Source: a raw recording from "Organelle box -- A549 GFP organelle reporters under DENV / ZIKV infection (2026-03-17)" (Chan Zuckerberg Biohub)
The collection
Live human A549 lung adenocarcinoma cells, each well carrying one GFP-tagged marker, were imaged in 3D every 6 h on a spinning-disk confocal in two uninfected wells, a Dengue-virus well and a Zika-virus well. With this marker there are 9 Dengue, 8 Zika and 18 uninfected fields.

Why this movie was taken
It is one field of the Zika well (D3), recorded as part of this survey and not chosen for what it shows. Left: GFP-tagged ACTB, a marker for the actin cytoskeleton, as a maximum projection that may not span the cells' whole depth. Right: label-free phase of the same field, one plane, reconstructed from brightfield. There are five frames, at 0, 6, 12, 18 and 24 h after the first; filming began a few hours after virus was added, dose not given. Scale 0.353 µm per pixel. GFP is shown with gamma 0.7 and fixed contrast, and the brightest parts can saturate. Bleaching, drift and focus are uncorrected. No channel reports which cells are infected. Cells can move, divide or detach unseen between frames, and fields of one well may overlap.

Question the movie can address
Do the GFP-actin signal and the appearance, number or arrangement of the cells change over 24 h in the Zika well, and does any change differ from uninfected wells?

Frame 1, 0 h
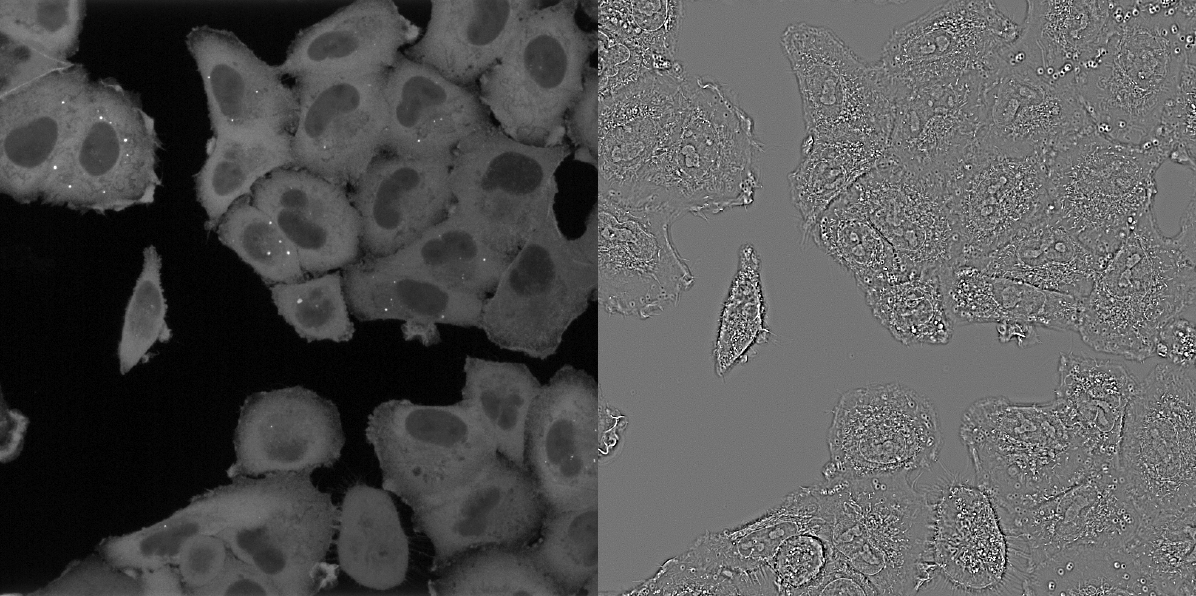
These A549 cells are lung epithelial cells that continually exchange actin between soluble monomers and filaments. The filaments form the cortex, the protrusions that move free edges and the belts that tension cell contacts, and they reshape the cell at division. GFP-ACTB reports both pools, so its even cytoplasmic haze probably includes much unpolymerised actin, while nuclei hold less and look darker. Zika virus replicates on ER membranes; in other work it reorganises the cytoskeleton and eventually kills many cells. The series asks whether such changes emerge over a day.

A few hours after virus addition, most cells are spread and attached in islands with bare substrate between them. Those at free edges carry ruffles and short spikes, where actin is being assembled, and few thick stress fibres are resolved. One spindle-shaped cell lies alone in the gap. Near the lower island, a compact oval cell trails fine retraction fibres and lacks a clear nuclear shadow, so it is probably entering mitosis. Several cells contain bright puncta, which could be actin aggregates, endosome-associated actin or tag clumps. One cell at the left, plain in phase, shows almost no GFP, so expression is uneven. Nothing yet distinguishes infected cells, and without the uninfected wells this is only a baseline.

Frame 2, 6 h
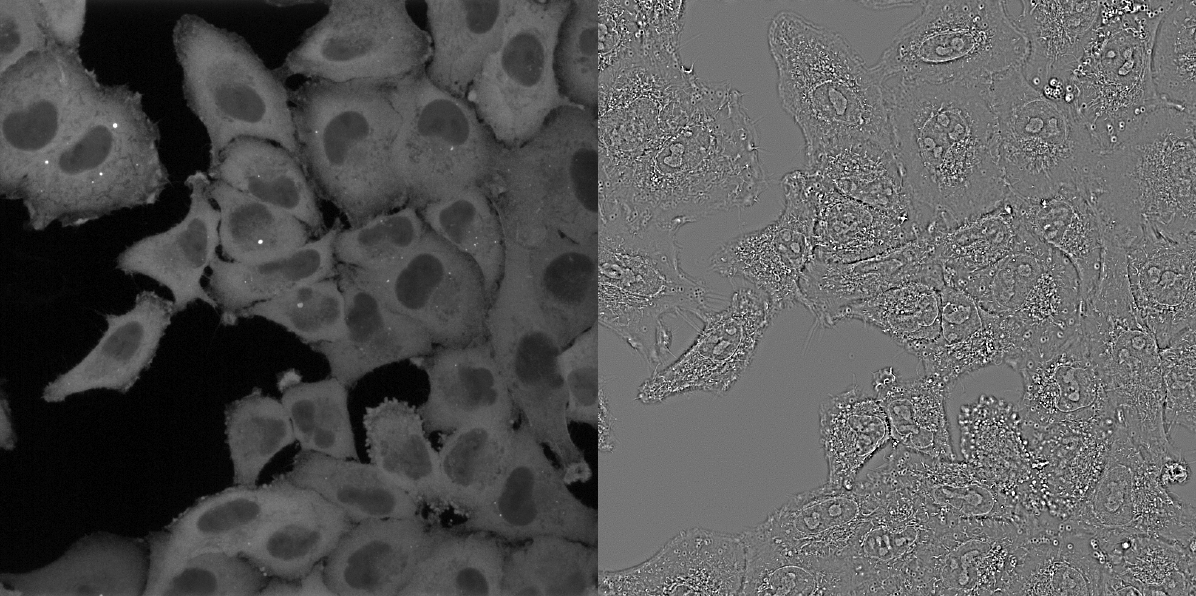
The cells are still dividing, crawling and holding together, with no sign yet of widespread virus-induced collapse. Cells now bridge much of the gap between the upper and lower islands, probably through migration and spreading at their actin-rich edges together with proliferation; they cover about 74% of the field, up from 64%. The lone spindle cell has shifted and broadened, with a ruffled end and a narrow tail that suggest polarised crawling. A neighbour now reaches into the gap almost to it.

Two smaller, adjoining cells occupy the place of one large rounded cell above the lower island, so they are probably its daughters. The compact oval cell is no longer recognisable; division is likely but untraced. Near its former site, where a broad cell was spread at 0 h, two adjoining compact cells both wear knobby blebs around their outer edges. They are probably sisters leaving mitosis: in other work, the actomyosin cortex is lost from the poles at mitotic exit (PMC8490981), which could let the membrane bleb. Early injury remains possible.

One perinuclear punctum seems to persist in the same cell, favouring a stable aggregate over a transient endosomal coat. GFP-actin remains mostly diffuse and similarly bright.

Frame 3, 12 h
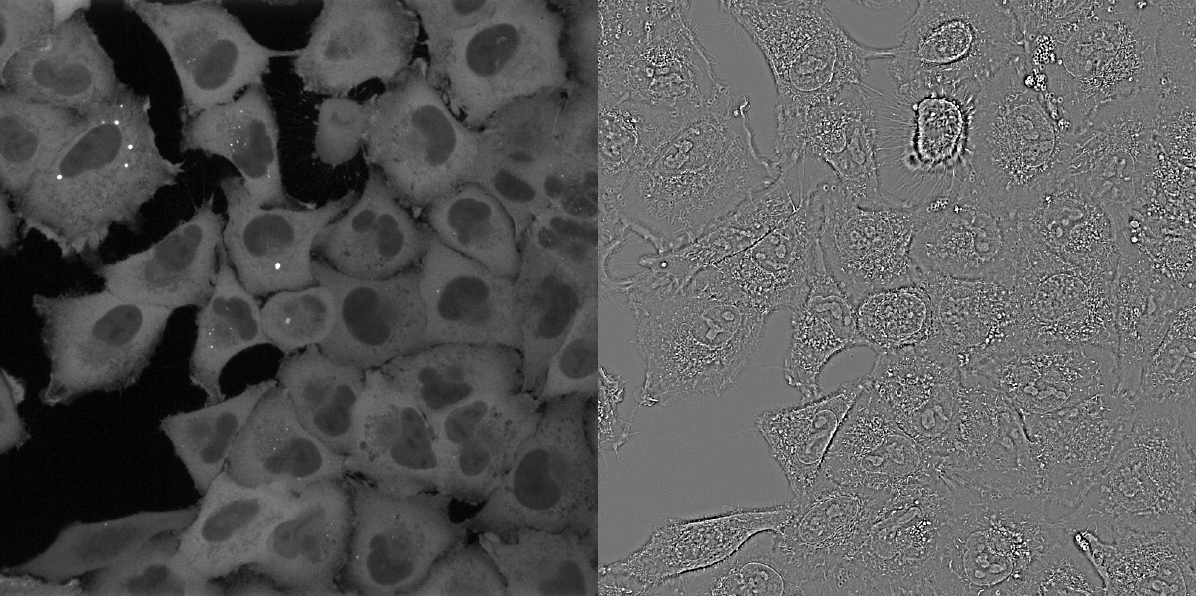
The cells continue to crawl, join and remodel, now covering about 82% of the field. The formerly lone spindle cell has broadened into a polygon and now meets its neighbour along a thin boundary, and cells have closed most of the lower gap. In the upper island, a cell has drawn in from its spread footprint, leaving radial retraction fibres. Mitotic rounding is the likeliest cause, though detachment before death is possible.

No heavily blebbed cells remain near the earlier site. Two spread cells lie there side by side, which favours a sister pair that respread after division over lethal injury, if they are the same cells. Both carry small GFP-ACTB-poor pits beside the nucleus, perhaps endosomes or lipid droplets.

Many nuclei are indented beside a rounded zone of weaker GFP-ACTB, where packed membranes may exclude cytosolic actin. In other work, Zika concentrates ER in perinuclear replication compartments (PMC10754076), but cells here had this layout at 0 h and uninfected A549 cells show it too, so an ordinary Golgi and organelle region is the simpler reading.

The large perinuclear punctum persists again. In the large left-hand cell the number of strong puncta has gone down and back up since 0 h, so aggregates need not be growing; some may lie outside the projected depth. Overall GFP-actin stays mostly diffuse.

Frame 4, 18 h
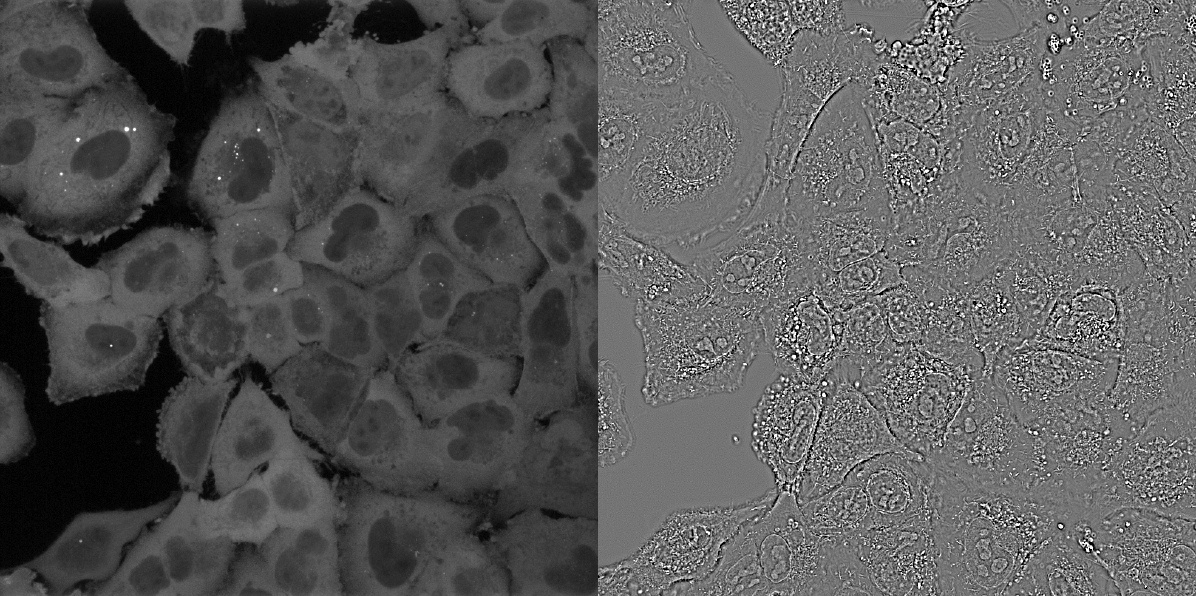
The cells have closed ranks, and a few now look stressed. Cells fill most of the upper gap and have narrowed the small lower one, while the large left-hand cell has spread a broad lamella rimmed by GFP-ACTB-rich ruffles, so actin-driven spreading still works there. The cell with the large perinuclear punctum has probably divided: two adjoining nuclei occupy its place, with one punctum beside the lower, as if one daughter inherited a stable aggregate.

Two adjacent cells lie where the retracted cell was, which favours mitosis without proving it. Both have mottled GFP-ACTB and coarse granules in phase, and a knobby, blebbed mass sits just above them. A few other cells, including one beside the narrowed gap, also show patchy actin and poorly outlined nuclei. In one of them, in the middle of the sheet, a sharp cleft wraps a lobed nucleus in phase, probably a vacuole opening around it. A neighbour at the free edge is packed with granules and fringed with blebs, but uninfected A549 cells can look like that too. Zika causes vacuolation in other work (PMC6971992), so early injury is possible, but so are crowding and ordinary stress. Most neighbours keep diffuse GFP-ACTB and clear nuclei, so any damage is patchy.

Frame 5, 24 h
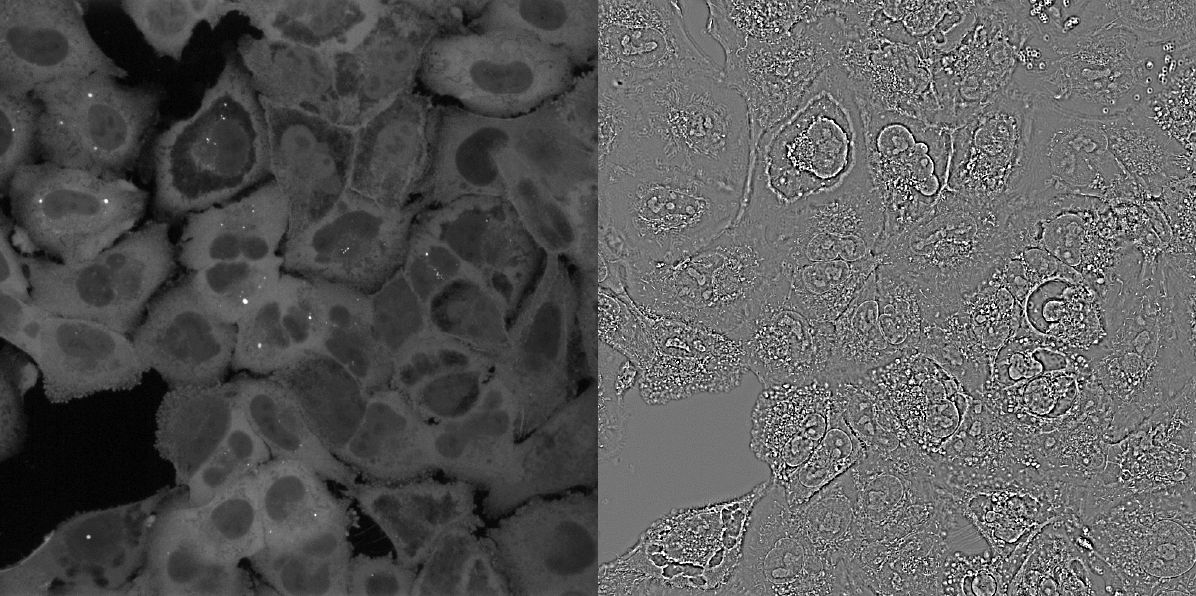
At least eight cells are now swelling large vacuoles inside while the cortex and edges hold, the strongest sign of injury so far. The cell near the upper gap with clustered puncta had even cytoplasm at 18 h; now a wide, smooth ring surrounds its nucleus with under half the GFP-ACTB of the outer rim, leaving actin in that rim and a juxtanuclear patch. The mid-sheet cell with a perinuclear cleft at 18 h apparently now holds a large crescent vacuole, and many vacuoles surround the nucleus of the lower-left spindle cell. One previously mottled upper cell also looks vacuolated: its sharply outlined lobes hold more GFP-ACTB than the space around them and contain nucleolus-like bodies, so they are probably nuclear lobes bulging into the swollen space.

In other work, Zika swells ER-derived vacuoles in a paraptosis-like death (PMC6971992), a probable explanation here. Three uninfected fields show no such vacuoles at this time, while another Zika field and a Dengue field do, which favours infection, though not Zika alone. Without a membrane or viral marker the origin stays unproven.

The cell now beside the lower gap has even actin and a clear nucleus, so the mottling there either passed or belonged to a cell that moved. Its free-edge neighbour still blebs.

The large left-hand cell has probably divided: two smaller cells share its place and bright puncta. Proliferation and vacuolation thus coexist.

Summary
A549 cells cycle actin between monomers and filaments to drive spreading edges, hold contacts and reshape themselves at division. At 0 h they formed islands with ruffled, spiky free edges and mostly diffuse GFP-ACTB. By 6 to 12 h cells had crawled, spread and probably divided into the gaps. A lone spindle cell broadened and met its neighbour, and another cell rounded up on retraction fibres at 12 h. Two adjoining blebbed cells at 6 h were replaced by two spread cells at 12 h, probably sisters respreading after mitosis. By 18 h most of the space between islands had closed, while a few cells had mottled actin and coarse granules, and one showed a sharp cleft around its nucleus. By 24 h at least eight cells held large vacuoles that excluded GFP-ACTB, yet most stayed spread and attached. Swelling of ER membranes by the infection is a probable cause, but no marker shows infection or the vacuoles' origin. Probable divisions continued alongside this damage.

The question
Partly. Cells went from covering 64% of this field to 88% in 24 h, and their number seems to rise. Two uninfected fields closed as well or better (56 to 93% and 53 to 92%), so closure is ordinary growth and spreading. Indented nuclei with a paler juxtanuclear zone, bright puncta and occasional blebbed, granular cells also occur without virus. What differs is vacuolation: large GFP-ACTB-poor vacuoles appear here and in another field of the Zika well at 24 h, but in none of three uninfected fields. A Dengue field has them too, so the change may be shared by both viruses. Median GFP-ACTB over the cells fell by about 18%, against 8% in the other Zika field and changes of +2 to -7% in the three uninfected ones. That is too small and variable to call a viral effect, since spreading, bleaching or focus could cause it. Only one Zika well and a few of the 8 Zika and 18 uninfected fields were compared, so counting vacuolated cells in all of them is the next step. In other work, wild-type A549 cultures infected with Zika at low dose kept normal confluency for 6 days (PMC7349056), so vacuolation need not mean early loss of the sheet.

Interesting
1. At 24 h, some vacuoles form rings or crescents around nuclei, and in one cell nuclear lobes seem to bulge into the space. Swollen ER or nuclear envelope could explain this, as could fused endosomes. The vacuoles are fairly certain; their origin is a guess. ER, nuclear-envelope and lysosome markers with viral antigen staining, filmed every few minutes, would separate these.

2. Some affected cells at 24 h show GFP-ACTB as thin lines along their contacts, with dimmer interiors. Junctional actin may outlast the cytoplasmic pool, or vacuoles may simply displace soluble actin and expose existing belts; a similar bright contact line in the left-hand island at 0 h fits the second. I am moderately sure of the pattern, not its cause. Phalloidin and E-cadherin staining, with 3D measurement of actin, would test it.

3. One large punctum seems to persist from 6 to 18 h and may pass to a single daughter. This suggests a stable aggregate inherited unequally, but identity across 6 h gaps is only probable. Puncta are as common in uninfected cells, and their number in one traced cell goes up and down, so they are not a sign of infection. Faster tracking, photobleaching recovery and phalloidin staining would tell tag aggregates from dynamic actin.

